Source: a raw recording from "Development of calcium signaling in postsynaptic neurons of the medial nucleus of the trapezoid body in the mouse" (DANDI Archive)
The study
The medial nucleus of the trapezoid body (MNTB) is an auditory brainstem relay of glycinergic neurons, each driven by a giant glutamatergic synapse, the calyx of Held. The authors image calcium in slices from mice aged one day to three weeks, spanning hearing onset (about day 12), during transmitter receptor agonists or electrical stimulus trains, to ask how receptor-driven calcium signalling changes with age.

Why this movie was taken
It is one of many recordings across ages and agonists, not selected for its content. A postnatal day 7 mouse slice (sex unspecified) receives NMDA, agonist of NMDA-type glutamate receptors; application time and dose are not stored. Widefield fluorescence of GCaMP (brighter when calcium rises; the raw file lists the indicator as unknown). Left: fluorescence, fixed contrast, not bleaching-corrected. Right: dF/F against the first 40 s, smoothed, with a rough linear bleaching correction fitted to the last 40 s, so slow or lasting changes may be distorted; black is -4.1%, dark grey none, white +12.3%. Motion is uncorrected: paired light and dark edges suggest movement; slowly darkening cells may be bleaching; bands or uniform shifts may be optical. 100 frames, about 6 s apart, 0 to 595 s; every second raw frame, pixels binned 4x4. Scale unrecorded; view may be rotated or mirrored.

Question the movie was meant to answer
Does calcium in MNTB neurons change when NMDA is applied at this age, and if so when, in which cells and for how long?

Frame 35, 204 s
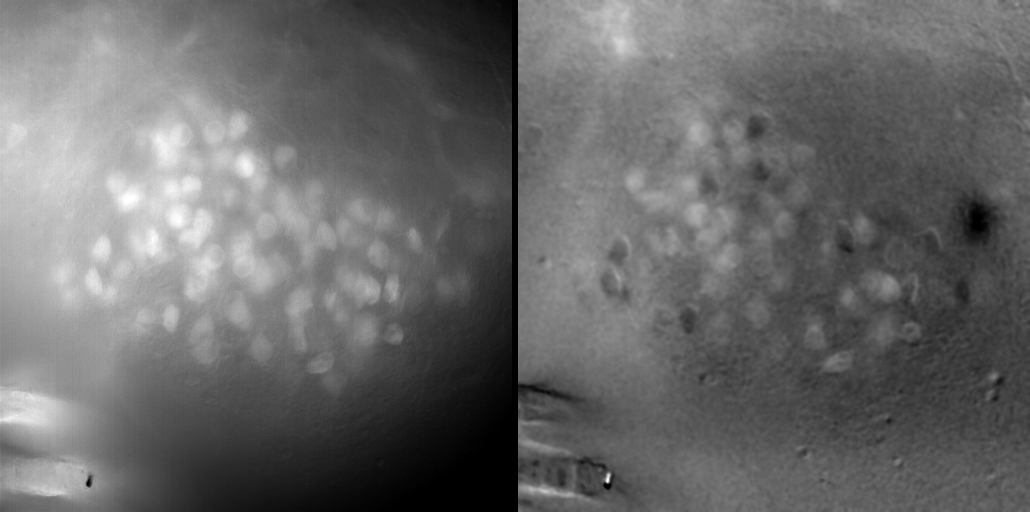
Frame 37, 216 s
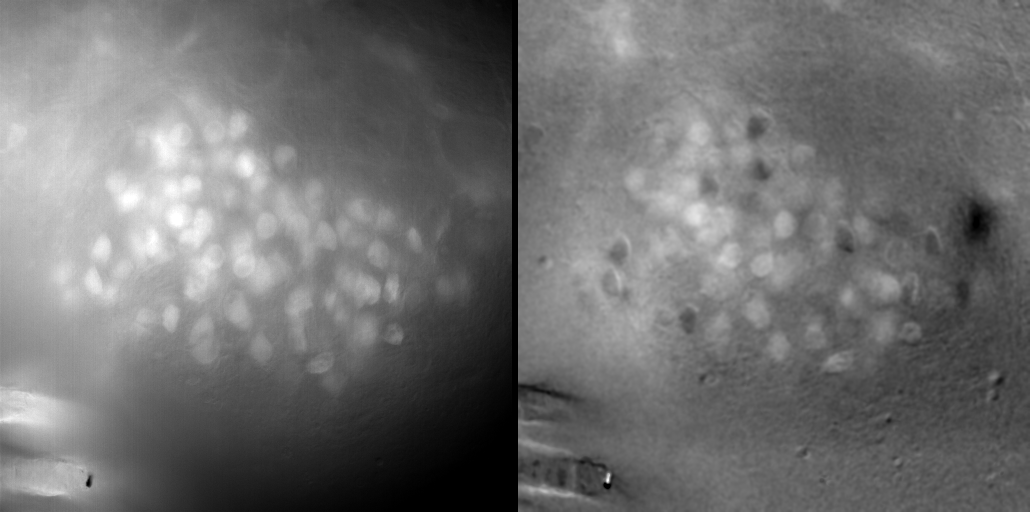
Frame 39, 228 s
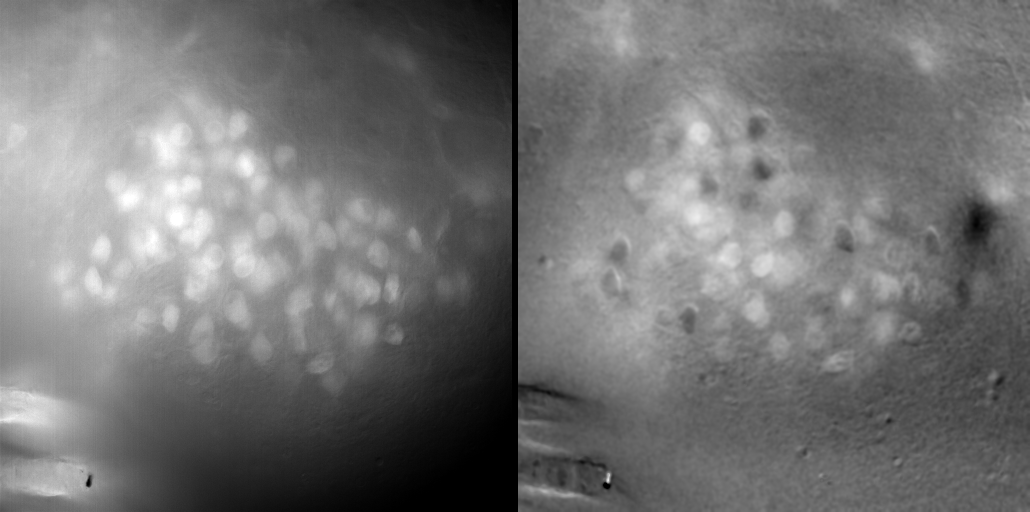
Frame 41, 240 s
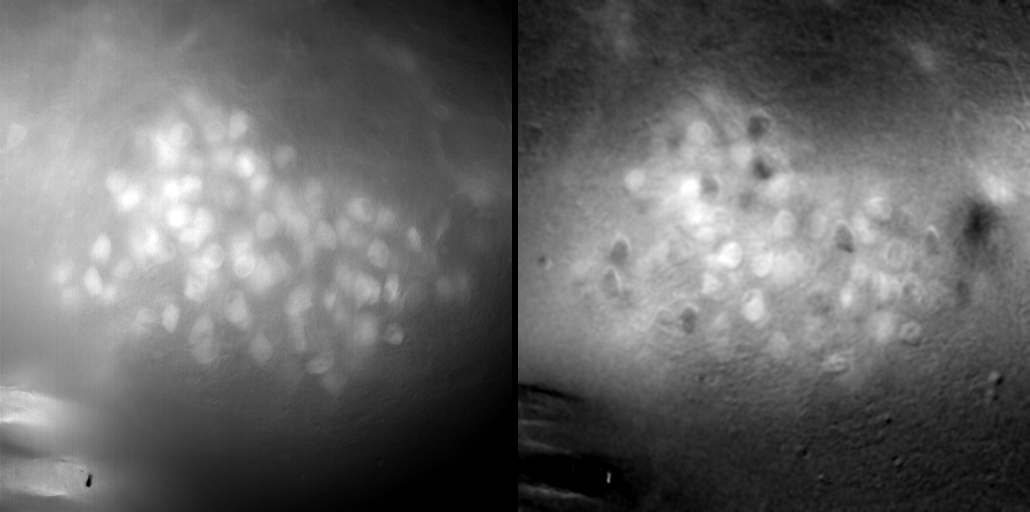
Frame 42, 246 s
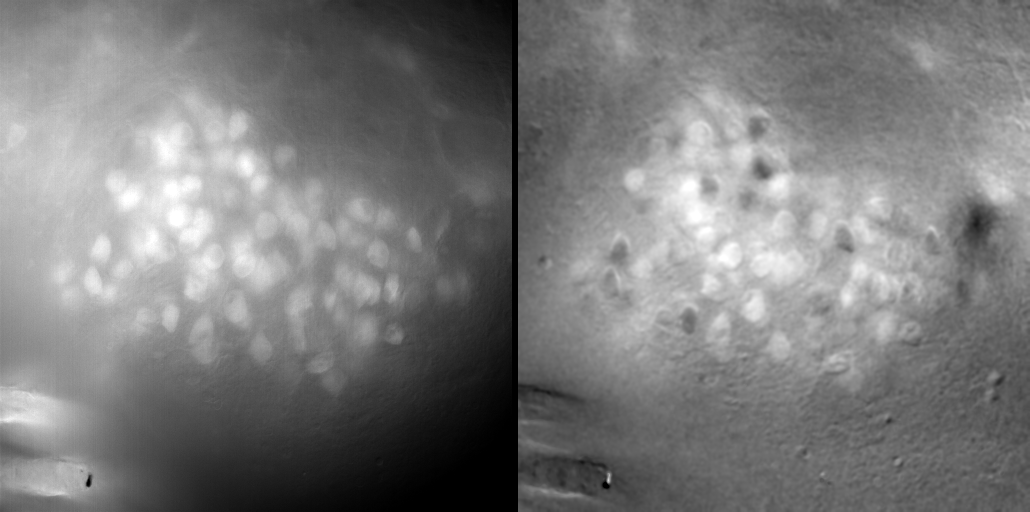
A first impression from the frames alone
Single neurons rise, lose their lead and rise again, the second time sometimes more strongly. Seen: the isolated upper-border soma appears weakly at about 198 to 222 s, merges with its surroundings by 240 s, then climbs within about 12 s to a larger peak near 288 s, when the nucleus as a whole is already declining. The lower-border soma shows a similar double rise. Inference: the second rise argues against simple lasting receptor inactivation and against one delayed drug arrival. Slow plateau-like depolarisations, burst episodes, store release or network drive could produce it. Growing diffuse light may hide how far calcium fell between the rises.

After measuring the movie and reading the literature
A few neurons respond to NMDA twice
In two of five NMDA recordings, a small minority of auditory brainstem neurons (5 of 95 in a week-old slice, 7 of 102 in a two-week-old slice) brightened, lost part or all of that brightness, and brightened again; the effect is firm in the older slice and depends on background correction in the younger one.

MNTB neurons in these slices answer NMDA with a slow calcium rise. The first reader thought that some cells rise, fade, and rise again. What speaks against this comes first. Of the two cells named that I could identify, only the upper-border one passes a strict test; the lower-border one has a shoulder and then a second climb. In the upper cell raw light never really falls between the rises. It plateaus while the surrounding light climbs, so the fall rests on background subtraction. The nearest non-responding cell implies a background share of 0.44-0.51, at which the dip drops to 0.3-0.4%; five others imply 0.75-1.01, at which it is 0.9% or more. Its two rises are also centred a few pixels apart, so two overlapping cells remain possible, as widefield light sums all depths.

What stands is its late rise. Raw light gains about 4% and peaks at 288 s while the tissue around it is dimming. The cell moves no more than 0.3 pixel and its edge stays sharp. Across the movie, 5 of 95 somata pass at two background weights, against 0 of 80 tissue positions (p=0.045), and one of those five is outside the main cluster.

The firm case is another animal, aged 14 days. There 7 of 102 somata pass against 0 of 80 (p=0.016), all seven also without any background subtraction, all with a larger second rise, and with matching footprints of 0.79-0.98. One cell goes 12.7, 8.6, 23% in raw light. Two other day-7 NMDA movies (0 of 55; 3 of 116 against 1 of 80), the AMPA movie of the same mouse (1 of 65) and the day-21 movie (0 of 43) show no excess. It is a minority behaviour in two of five NMDA movies and says nothing about age.

The reader's inference is partly right: one inactivating response, or one late drug arrival, cannot by itself make a cell rise twice. The cause is untested. I favour an early NMDA response that wanes, then a delayed regenerative depolarisation; in the day-14 movie second rises come with the diffuse light, but the day-7 upper cell fires after it. Drug timing is not stored, so stepwise delivery may contribute.

The paper averages 8-12 cells and reports peak and area; I found no text on double rises and could not see Fig. 1G's individual traces. The nearest paper opened shows a delayed, cell-specific second calcium stage in cultured neurons, but a lasting one. What is left as new is a recovering second rise in a few MNTB neurons.

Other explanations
1. Background over-subtraction creates the fall: about 0.3 for the main upper soma, higher for the lower soma, about 0.02 for P14. For: raw plateau, halo in the fall footprint, nearest non-responder weight only 0.44-0.51. Against: five other non-responders 0.75-1.01; raw dips in 7/7 P14 somata.
2. Two overlapping cells at different depths, each rising once: about 0.25 for the main upper soma, about 0.05 for P14. For: widefield, shifted centroid, footprint 0.57-0.81. Against: a later cell would not by itself lower the first signal; P14 footprints 0.79-0.98.
3. Movement or focus: about 0.03.
4. Flicker bands: about 0.03; 5/95 with both-weight test becomes 6/95 without interpolation, P14 stays 7/102.
5. Stepwise drug delivery or wash: about 0.2 as contributor. Timing not stored; NMDA given with glycine. Against: second peaks differ by about 36 s (252-288 s) in one field and most neighbours rise once.
6. Spreading-depolarisation-like wave: about 0.15. For: diffuse light moves across the field (rho 0.78 vs x main; 0.87 vs y P14). Against: cell peaks follow weakly; upper soma fires after it.
7. Store/mitochondrial release or delayed calcium deregulation: about 0.1. For: delayed, cell-specific second rise. Against: it recovers within minutes.
8. A single rise with receptor inactivation cannot make two rises alone, but may cause the fall.

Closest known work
Nearest opened: PMC9313431, cultured cortical neurons in toxic glutamate: initial NMDA-receptor calcium rise, then delayed calcium deregulation with stochastic timing between neurons. Same: two stages, cell-specific delay. Differs: glutamate, culture, lasting collapse. Left as new: a recovering second rise, under NMDA, in a few MNTB neurons in slice.
PMC13679670 (opened): same dataset; averaged peak and area only.
PMC10417153 (opened): NMDA calcium imaging in P7-9 rat cortical slices; no double rise in the passages read.
PMC6199391 (opened): no match for biphasic, secondary, delayed or second peak.
PMC3475713 (abstract only): NMDA alone causes TTX-resistant voltage oscillations in neonatal mouse spinal Hb9 interneurons; electrical, other region.
PMC9140167 (abstract only): NMDA and locus coeruleus network rhythm.
PMC12540463 (abstract only): spreading depolarisation, a lead only.
Search was limited to openly licensed titles and abstracts.

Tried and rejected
Correction to my first draft: I called the non-responder with weight 0.87 the nearest; the nearest is the one with 0.44 (0.51 after removing fading), which weakens the main movie's dip. Looser dip test gave 10/102 in P14 and 7/95 in main; replaced by the strict count. The first peak counter was non-specific at ring weight 0.85 (57/80 null positions with a peak). Raw light without ring subtraction was useless as a population test: nulls scored as often as somata; only with the strict test does it separate in P14 (7 v 0). AMPA 7/65 v 1/80 (p=0.015) in the loose test fell to 1/65 in the strict one, so dropped. Spatial order of second rises: dropped (rho 0.38 main, about 0 P14). General P7 feature: rejected. Projection and excerpting: widefield light sums depths, so out-of-focus neuropil or an overlapping cell could produce the P7 upper-soma dip; every second raw frame was kept, which cannot create a dip lasting 30 s or more but blurs event timing; 4x4 binning and 8-bit display decoding are small against soma averages (noise about 0.1%, r=0.995 with the dF/F panel).

